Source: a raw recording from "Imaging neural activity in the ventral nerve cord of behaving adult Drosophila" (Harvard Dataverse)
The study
The authors open the dorsal thorax of tethered adult female flies on an air-supported ball and record nerve cord and neck connective activity by two-photon imaging while the legs remain free to move.

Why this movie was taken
It is one of many trials made to assess the functional properties of DNa01, a descending neuron pair whose axons project to leg neuromeres. Left: x-z cross-section of the neck connective; cyan GCaMP6s (calcium), red tdTomato (activity-independent), white both. Cyan rising relative to red reports calcium; shared shifts or changes suggest tissue motion. Spots are not individually identified and may include other axons; fly left/right is unrecorded. 0.104 µm/px horizontally; depth scale unknown. Right: infrared side view, yellow tint marking movement, black where video is missing (covers 0.7-235.5 s). 325 frames, 0.727 s apart, 0-235.5 s; two-scan means, smoothed, no added motion correction. Single behaviour snapshots do not resolve steps or walking direction. Air puffs at 50.1 and 129.5 s; otherwise behaviour is spontaneous. No control group.

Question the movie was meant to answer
Does calcium in these axons change over the trial, and is any change related to the fly's behaviour?

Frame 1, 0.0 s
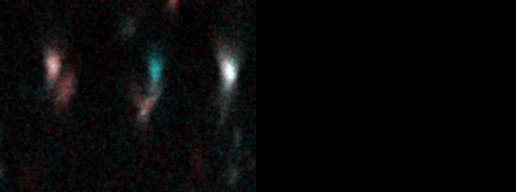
The neck connective carries the axons that link the fly's brain to its ventral nerve cord, and here it is cut optically in cross-section, so each axon appears as a compact profile. The DNa01 neurons are a descending pair whose axons run through this cable to the leg neuromeres, where they can influence leg motor circuits. When such an axon fires, voltage-gated channels probably admit calcium; GCaMP6s binds it and brightens, then fades over a second or more, so single spikes are blurred together. tdTomato ignores calcium and serves as the reference for movement and expression. The trial asks whether calcium in these axons changes as the fly behaves spontaneously and after two air puffs.

At the start, the labelled axons already differ. One outer profile is strong in both markers, the opposite outer pair is weighted toward tdTomato, and between them a GCaMP-rich profile adjoins a more mixed one. The difference could mean unequal calcium, but unequal expression of the two proteins would look the same, so only later changes within each profile can separate these. Which profiles are DNa01 is unknown, and with the fly not yet on video, nothing here can be tied to behaviour.

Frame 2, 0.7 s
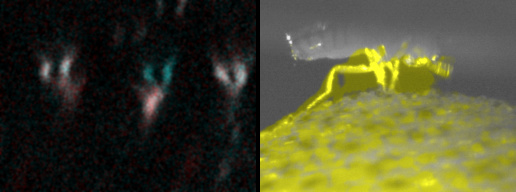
The fly is moving, and its neck connective is being displaced with it. The legs and the ball surface beneath them are both marked as moving while the thorax stays largely unmarked, which fits leg activity turning the ball, although this one snapshot cannot show whether the fly is walking.

Nearly every labelled axon profile now appears twice, with a similar sideways offset of about 2 µm in both markers. No new axons have appeared: the cable probably shifted between the two averaged scans, perhaps pulled by muscle contraction in the neck or thorax. Splitting the signal between two positions also explains why the strong outer profile is dimmer, so its fading should not be read as falling calcium.

The upper member of the opposite outer pair has lost its tdTomato bias and looks more balanced. That could be a modest calcium rise as the fly moves, but displacement through the imaging plane could produce it too, so it needs to persist to count.

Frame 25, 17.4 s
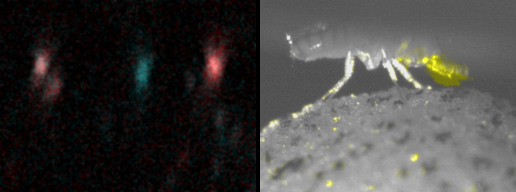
The outer axons went through a bout of raised calcium while the fly was moving, then fell back once it stopped. The strong outer axon led: it was GCaMP-rich by 1.5 s and most so near 2.9 s, while the opposite pair was still tdTomato-weighted. One member of that pair then rose sharply between 4.4 and 8.0 s and stayed high at 8.7 s as the strong axon began to fade. Its tdTomato-weighted neighbour did not follow, which argues against displacement alone. Fly and ball were still from 9.5 s, and both axons had become tdTomato-weighted by 11.6 s, as expected if firing stopped and calcium was cleared.

Legs and ball moved again for about 3 s from 13.8 s, but both axons rose only partly, the strong one least. That bout may have been too short to load them, or may have carried little drive. Now the ball is nearly still and the moving limbs, probably forelegs, may be grooming. In other work DNa01 activity predicts turning (PMC12279373), so the unequal timing could reflect steering, though no turn is resolved here.

The mixed central profile has been absent in both markers since about 11 s, probably because it left the imaged plane.

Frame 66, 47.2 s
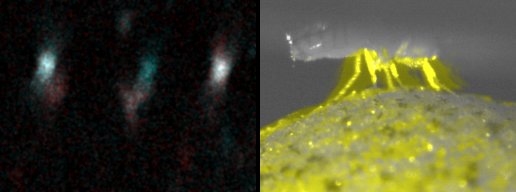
The two outer axons repeatedly load with calcium during bouts of leg movement and clear it when the ball stops. With the ball still and only the probable forelegs moving, both had drained to a low by 20.4 s. Movement then resumed, and the pair's member was modestly raised at 22.5 s. The ball slowed again at 26.2-26.9 s, and both axons were low at 27.6 s, just as broad motion returned. By 32.0 s the pair's member was strongly GCaMP-rich and the strong axon about balanced, and both remained partly raised at 37.1 s. By 42.2 s, with the ball still and only the probable forelegs moving, both were strongly tdTomato-weighted. They are high again now, about 3 s after the fly restarted at 44.3 s and before the first puff, so this rise is spontaneous.

Their lowest values amid movement fall within a second or two of a restart, as expected from indicator lag or drive that builds up, so they need not mean that some kinds of leg movement fail to recruit the axons.

The mixed central profile comes and goes in both markers, during movement and at rest, which fits displacement through the plane. Displacement poorly explains the outer axons, because the pair's neighbour stays tdTomato-weighted and the central GCaMP-rich profile does not follow their rises.

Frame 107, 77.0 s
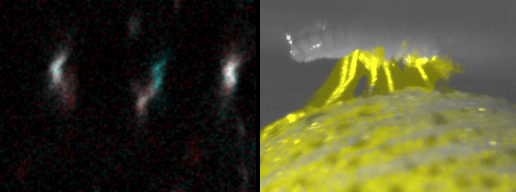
The two outer axons can load calcium independently, and each takes the lead in turn. The strong axon was already losing calcium from 48.0 s. The fly paused at 49.4 s, the first puff at 50.1 s fell within that pause, and legs and ball were moving again by 50.9 s. The strong axon was still heavily tdTomato-weighted at 52.3 s, while the pair's member had only dipped and recovered. tdTomato persisted in the strong axon, so it probably lost calcium rather than left the plane. The puff may have prompted the restart, but it did not begin that fall.

Both axons were raised at 62.5 s. The pair's member then fell from about 64.7 s while the ball still moved broadly, and the strong axon overtook it, reaching as high a ratio as any so far near 69.8 s. Such a reversal would suit a turn, since left-right differences in DNa01 follow body rotation in other work (PMC12778575), but no turn is resolved here. The pair's member was GCaMP-rich again by 72.0 s.

The fly then stood completely still at 74.2-75.6 s, and both axons drained until they were tdTomato-weighted. Now, about 1 s after it moved again, both are back near balance and rising. This stop and restart strengthen the tie to leg and ball movement.

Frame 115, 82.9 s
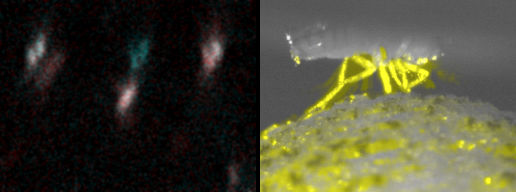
The two outer axons finish reloading with calcium after the restart and then clear much of it within about 6 s. The pair's member became GCaMP-rich first, at 77.8 s, while the strong axon was still near balanced. By 79.2 s both were high, and the strong axon had fallen by 80.7 s. Now it is tdTomato-weighted, while the pair's member is nearly balanced. This offset suggests shared drive with one-sided differences, perhaps steering commands.

The rise came as the fly stepped or pushed with outstretched legs and the ball was moving broadly. As calcium fell, ball motion became patchier and several legs folded under the thorax while still moving. The drive may therefore favour propulsive leg use over limb motion itself.

The connective shifted about 2 µm sideways, but that moved every profile together. The pair's tdTomato-weighted neighbour did not share the rise, so displacement poorly explains the ratio changes.

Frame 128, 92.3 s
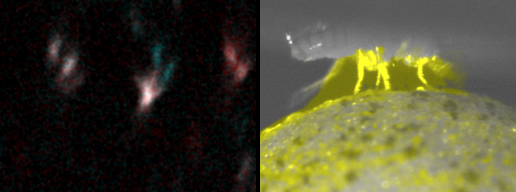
The two outer axons clear calcium as the fly settles and begin to reload once it moves again. Both were draining as the ball slowed from 83.6 s, and each lost calcium at a similar rate. By 87.2 s, with the ball and most legs still and only the probable forelegs moving, both were strongly tdTomato-weighted. This third such fall strengthens the case that foreleg movement alone does not recruit them.

At 89.4 s the connective shifted about 1.5 µm, doubling the profiles, yet both axons stayed tdTomato-weighted, so sideways displacement alone does not mimic a calcium rise. Leg and ball motion returned at 90.1 s. The pair's member began to recover at 91.6 s and is near balanced now, while the strong axon starts to rise only now and lags. The delay may reflect slow indicator loading or drive building after movement begins; the asymmetry may again be steering. The central profiles persisted through the pause without following these changes.

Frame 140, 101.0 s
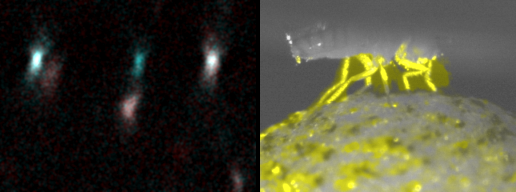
The two outer axons now reload with calcium during one continuous bout of leg and ball movement, and they trade the lead as they do so. The pair's member was ahead at 93.8 s, while the strong axon was still tdTomato-weighted. By 95.2 s the strong axon had caught up, by 96.0 s it had passed, and at 96.7 s it was clearly GCaMP-rich while the pair's member had slipped back to near balanced. The order then reversed: the pair's member rose from 98.1 s and is strongly GCaMP-rich now, while the strong axon, raised again at 99.6 s, is back near balanced.

The strong axon's ratio shifted within about 1.5 s, so slow indicator loading poorly explains its earlier lag; its drive probably arrived after movement began. If these are the left and right DNa01 axons, alternating dominance could reflect changing steering commands, though no turn is resolved.

The connective kept shifting, but the pair's neighbour stayed tdTomato-weighted and the central GCaMP-rich profile did not follow either rise, so displacement is an unlikely cause.

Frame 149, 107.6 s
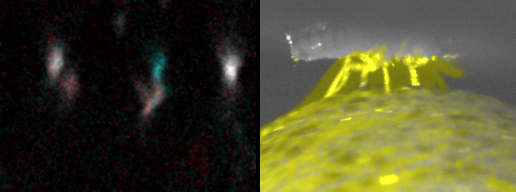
The two outer axons unload calcium as the fly stops completely, then reload within seconds of its restart. At 101.8 s the ball and most legs had nearly stilled, yet the pair's member was still GCaMP-rich. By 103.2 s the strong axon was heavily tdTomato-weighted while the pair's member had only fallen to near balanced, turning tdTomato-weighted by 104.7 s. Its later fall may simply reflect its higher starting calcium, since GCaMP6s takes a second or more to fade.

Legs were moving again at 104.7 s with both axons low, so the visible rise follows movement onset, though indicator lag could hide earlier firing. As the ball moved broadly, the pair's member neared balance at 105.4 s but then slipped back, and by 106.9 s it was tdTomato-weighted. The strong axon rose steadily instead, drew level at about that time and is balanced now, slightly ahead of the pair's member. The order of recovery therefore changed within this one restart, which fits drive that differs between sides from moment to moment, such as steering. The central GCaMP-rich profile stayed GCaMP-rich throughout, so it does not track these stops and starts.

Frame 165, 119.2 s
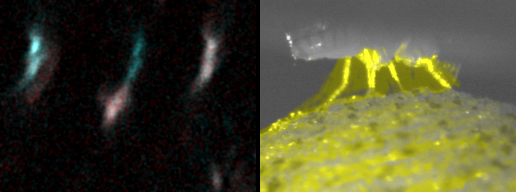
The pair's member now holds high calcium through about 10 s of continuous leg and ball movement, while the strong axon rises and falls repeatedly. The pair's member turned GCaMP-rich by 109.8 s and was still so at each later time, including now. The strong axon was slightly tdTomato-weighted at 109.8 s, moderately GCaMP-rich at 113.4 s, tdTomato-weighted again at 115.6 s, up at 117.0 s and back near balance now. Movement therefore seems to go with sustained drive on one side and intermittent drive on the other. A turning bias with brief steering corrections would fit, but neither is resolved here. No puff fell in this interval, so the activity is spontaneous.

The connective kept shifting, doubling or smearing every profile, yet the pair's neighbour stayed tdTomato-weighted and the central GCaMP-rich profile kept its ratio. The mixed central profile brightened in both markers at 111.2 s, as expected if displacement brought more of it into the plane.

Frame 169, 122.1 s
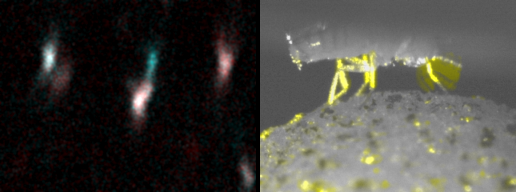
The two outer axons are shedding calcium again as this long bout of movement ends, and they do not start together. The pair's member began first, falling from its high ratio at 119.2 s to a much smaller GCaMP excess by 120.7 s. Meanwhile the strong axon made one more small rise, turning slightly GCaMP-rich at 119.9 s and staying near balanced at 120.7 s. By 121.4 s it was tdTomato-weighted, and it is more so now. The pair's member remains only slightly GCaMP-rich.

Both falls were under way while the ball was still moving broadly and legs were extended; only now is the ball nearly still, with legs drawn in and the probable forelegs still active. Because GCaMP6s lags firing, the drive to both axons probably weakened before the stop rather than because of it. That would suit a descending command being withdrawn, but equally a steering change. The second puff has not yet come, so the stop is spontaneous.

The mixed central profile brightened in both markers, consistent with displacement, while the pair's neighbour stayed tdTomato-weighted.

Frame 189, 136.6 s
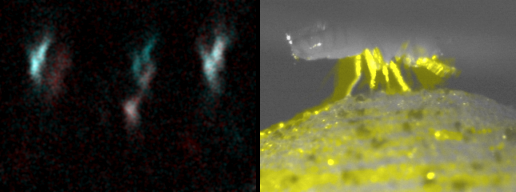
The second puff finds the fly still and both outer axons drained, and movement returns before either visibly loads with calcium. The slowing at 122.1 s was brief: legs and ball were moving broadly by 124.3 s, and the strong axon, heavily tdTomato-weighted then, had partly reloaded by 126.5 s. The fly stopped completely at 127.2-128.7 s, and both axons drained toward strongly tdTomato-weighted. Movement restarted at about 129.4 s, within one frame of the puff at 129.5 s, so which came first is not resolved; the puff may have prompted the restart.

Both axons stayed low at 131.6 s despite vigorous leg and broad ball motion, turned GCaMP-rich by 134.5 s and are higher now, the pair's member more so. A lag of more than 2 s is long for GCaMP6s alone, so the drive probably built up after movement began. This rise is no faster or larger than those after spontaneous restarts, so the puff cannot be credited with it directly.

The central GCaMP-rich profile doubled with displacement but kept its ratio, so motion poorly explains the late rises.

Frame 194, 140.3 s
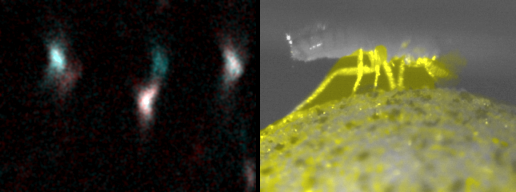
The strong outer axon loses calcium during a brief slowing of the ball and regains it once broad motion resumes, while the pair's member stays loaded. The strong axon slipped from GCaMP-rich to near balanced at 137.4 s, as ball motion became patchy, and was tdTomato-weighted by 138.1 s, when the ball had nearly slowed to a stop but the legs were still moving. It was lowest at 138.8 s, although the ball was already moving broadly again, then recovered through 139.6 s to about balance now. GCaMP6s lag could account for part of that delay.

The pair's member only dipped toward balance at 138.1 s and was clearly GCaMP-rich again by 138.8 s. It recovered sooner partly because it had lost less. Because the order of recovery has differed between restarts, this one-sided dip is better put down to drive that briefly differed between the axons, possibly steering, than to a fixed difference between them.

The strong axon kept its tdTomato, the central GCaMP-rich profile kept its ratio and the mixed one brightened in both markers, so displacement poorly explains the one-sided dip.

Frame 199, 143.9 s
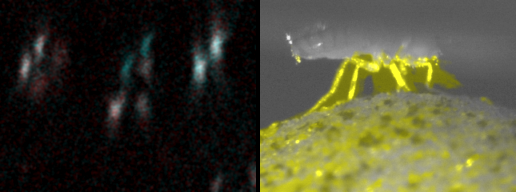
The two outer axons swap calcium dominance during continuous leg and ball movement. The pair's member was ahead at 140.3 s, and both axons were GCaMP-rich by 141.7 s as the strong axon rose from balance. The pair's member then slipped toward balance from 142.5 s while the strong axon stayed high, keeping a clear GCaMP excess at 143.2 s. Now the strong axon remains about as GCaMP-rich, and the pair's member is near balanced.

This reversal, like those near 70 s and 97 s, means a fixed difference between the axons cannot explain the asymmetry alone; it suits drive that moves between sides, as changing steering commands might, but no turn is resolved. Because the fly never stopped, the pair's member probably lost drive without movement ending.

The connective shifted repeatedly and split the profiles, which exaggerates the strong axon's brightness when its images merge at 143.2 s. Shared displacement should not move the two ratios in opposite directions, however, and the central GCaMP-rich profile kept its ratio.

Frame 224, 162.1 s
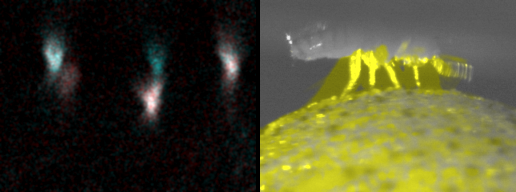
The two outer axons clear calcium when the fly pauses, then reload unequally after it moves again. The pair's member had retaken the lead by 146.8 s while the strong axon slipped to near balance. At 149.0 s the ball and most legs were still, with only the probable forelegs active, and by 149.7 s both axons were tdTomato-weighted, the strong one heavily. They remained low at 152.6 s, when legs and ball had only just resumed moving.

The pair's member was GCaMP-rich by 156.3 s, while the strong axon was still tdTomato-weighted. The strong axon then rose toward balance at 157.8-158.5 s as the pair's member fell to the same level, but had dropped again by 159.2 s. Now the pair's member is clearly GCaMP-rich and the strong axon near balance. Both rises and falls came amid broad ball motion, so drive to each axon probably waxed and waned within the bout, perhaps with steering; no turn is resolved.

The mixed central profile's brightness varied in both markers, consistent with displacement, while the central GCaMP-rich profile kept its ratio.

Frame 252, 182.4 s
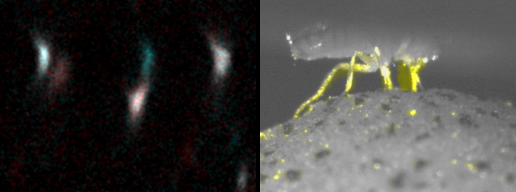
The two outer axons again drain calcium during a full stop and reload unequally after the restart. Both were GCaMP-rich at 165.7 s as the fly moved. By 168.6 s, with ball and legs almost motionless, the strong axon was heavily tdTomato-weighted and the pair's member only slightly so. The fly moved again at 170.8 s. The pair's member was GCaMP-rich by 172.3 s and stayed high at 175.9 s. The strong axon, still tdTomato-weighted at 172.3 s, reached balance by 173.8 s, fell back by 175.9 s and was GCaMP-rich at 177.4-178.8 s.

The strong axon was therefore driven early in this bout, but intermittently, while the pair's member received steadier drive. One-sided steering commands would fit, though no turn is resolved.

Now the ball is nearly still while some legs move. The pair's member remains GCaMP-rich and the strong axon is near balanced, probably residual calcium from a recent stop, though continued firing is possible. The central GCaMP-rich profile kept its ratio even when displacement doubled it.

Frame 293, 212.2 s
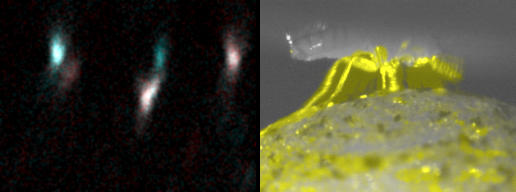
The two outer axons twice drain calcium at rest and reload over seconds once the fly moves, in no fixed order. A brief movement at 183.2-183.9 s returned the strong axon to about balance while the pair's member kept falling. By 187.5 s the ball was still, only the probable forelegs were moving, and both axons were strongly tdTomato-weighted, again showing that foreleg movement alone does not recruit them. After the restart at 189.0 s the strong axon rose first, at 189.7 s, but the pair's member overtook it by 191.2 s and was mildly GCaMP-rich at 192.6 s, with the strong axon lagging.

The whole fly stood still at 197.0-201.4 s, and both axons drained again. They were tdTomato-weighted at 202.1 s because the bout was only beginning, so indicator lag can explain that. The pair's member was GCaMP-rich by 205.7 s and the strong axon near balance at 206.5 s; both dipped as the ball slowed at 207.2 s. The pair's member is strongly GCaMP-rich now, while the strong axon remains slightly tdTomato-weighted. Sustained one-sided drive would suit a turning bias, though no turn is resolved.

The mixed central profile's brightness was not set by rest, and the central GCaMP-rich profile kept its ratio.

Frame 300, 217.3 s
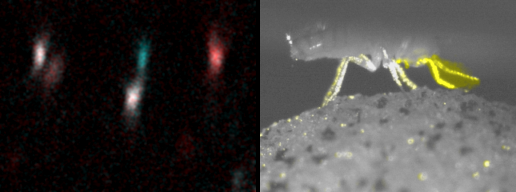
The two outer axons drain calcium as the fly stops, and a brief restart fails to refill them. The strong axon reached near balance at 213.0 s during broad ball motion, but was tdTomato-weighted by 215.1 s, when legs and ball were nearly still. The pair's member started higher and had slipped from a clear GCaMP excess to a slight one.

Legs and ball moved broadly again at 215.9 s and the ball was slowing by 216.6 s, yet the strong axon kept losing calcium and the pair's member gained little. This bout may have been too short for GCaMP6s to show new firing, or it may have carried little descending drive. Now the ball is still, the probable forelegs are moving, the strong axon is heavily tdTomato-weighted and the pair's member near balanced, which its higher starting load could explain.

The strong axon kept its tdTomato, and the central GCaMP-rich profile kept its ratio even when displacement split it, so calcium loss is the likelier cause.

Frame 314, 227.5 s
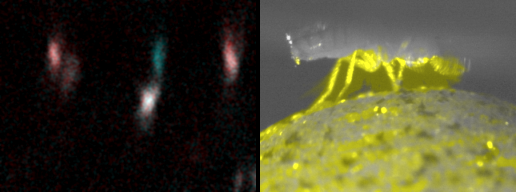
The two outer axons drain to a low-calcium state during a sustained rest, then start reloading together once the fly moves again. The pair's member went from near balanced to tdTomato-weighted by 218.8 s and strongly so by 222.4 s, so its earlier balance was probably residual calcium left after firing stopped. The strong axon stayed low throughout. The probable forelegs were active early in the rest, again without raising either axon, and at 222.4 s the whole fly was almost motionless.

The fly restarted at 225.4 s, and legs and ball were moving broadly at 226.1 s with both axons still low, a delay that indicator loading could partly explain. The pair's member moved first, at 226.8 s, but now the strong axon has jumped within one frame to at least its level, and both are only mildly tdTomato-weighted. Like the restarts at 105 and 189 s, this argues against a fixed recruitment difference and leaves room for bout-dependent drive, perhaps steering.

The connective shifted 2-3 µm, but the central GCaMP-rich profile kept its ratio.

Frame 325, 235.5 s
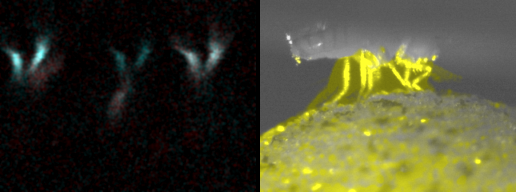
The two outer axons end the trial loaded with calcium after reloading in changing order. At 228.3-229.0 s, with legs moving and ball motion patchy, both were still tdTomato-weighted, the strong axon less so. By 230.4 s the pair's member was clearly GCaMP-rich and the strong axon about balanced, so calcium rose within about 1.5 s. The strong axon stayed near balance through 232.6 s despite broad ball motion, became GCaMP-rich at 234.0 s and is only slightly less so now, while the pair's member remains high. Each is close to the top of the range it has shown in this trial, so the pair's member's higher ratio need not mean stronger firing; unequal expression of the two proteins could set it.

The connective's shift splits each profile, and the mixed central one dimmed in both markers, but the pair's neighbour and the central GCaMP-rich profile kept their ratios.

Across the trial, calcium in these two axons rises within seconds of leg and ball movement and drains at rest. That is an association; neither their identity as DNa01 nor a link to turning is established here.

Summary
Descending axons in the neck connective carry brain commands to leg circuits; GCaMP6s reports their calcium with delay, against tdTomato. Two outer axons repeatedly loaded calcium during bouts of leg and ball movement and drained over a few seconds at rest. Both were raised at 6.5-8.7 s, drained by 11.6 s, and were high again at 47.2 s, before the first puff. Falls accompanied stops or near-stops at 42.2, 75.6, 87.2, 103.2, 128.7, 149.7, 168.6, 197.7 and 218.8 s.

The axons also diverged within movement: the strong one led at 2-5, 68-70, 96-97 and 143-144 s, the pair's member at most other times. Both puffs fell at or near the end of a pause, and movement returned within about a second. After the second, both axons turned GCaMP-rich only by 134.5 s. At 235.5 s both were near the top of their ranges.

The pair's neighbour stayed tdTomato-weighted and the central GCaMP-rich profile did not follow them, although the connective wandered over about 4 µm and often doubled profiles. This suggests the outer axons' changes were largely calcium, probably from firing.

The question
Yes for calcium and movement, as an association. The GCaMP-to-tdTomato ratios of two outer axons rise and fall while the neighbouring profile does not. Both ratios follow ball movement with a lag of about 1.5 s (correlation about 0.7; near zero for the neighbour). Both are low after a few seconds of rest (87.2, 187.5, 222.4 s) and often high during movement (47.2, 141.7, 165.7 s). When both were low despite broad movement (27.6, 131.6, 202.1 s), the fly had restarted no more than about 2 s earlier, so indicator lag or slowly building drive may explain it. The same fly showed the same pattern in a trial without puffs.

The movie cannot show that these axons are DNa01, that calcium follows turning, or which causes which. Recordings of identified DNa01 show hyperpolarization when the fly stops and firing that predicts steering (PMC12279373), which fits but does not identify these axons. Spontaneous rises and the lack of a control group prevent crediting the puffs. One fly cannot establish generality.

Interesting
1. The two axons trade calcium dominance within continuous movement (68-70, 96-97, 143-144 s). Left-right steering drive could do this. I am fairly confident of the reversals, but not of the cause. Test: identify both axons and correlate their ratio difference with measured ball yaw.

2. The order of reloading is not fixed. Judged by time to half of each axon's own rise, the pair's member came first at seven restarts (such as 90.1 and 170.8 s), the strong axon at five (such as 105.4 and 189.0 s), with two ties. The strong axon's apparent lag partly reflects its lower ratio range, perhaps from unequal expression. Order may depend on each bout's first turn. Confidence is moderate for the variable order, low for its cause. Test: record faster and align many restarts to movement onset and turn direction.

3. Probable foreleg movement with the ball still left both axons draining (42.2, 87.2, 187.5 s), much as in complete stillness (75.6, 197.7 s). They may serve locomotion rather than all leg use, including possible grooming. Confidence is moderate, because forelegs and grooming are only inferred. Test: score grooming from multiple cameras, elicit it with dust, and compare it with walking.

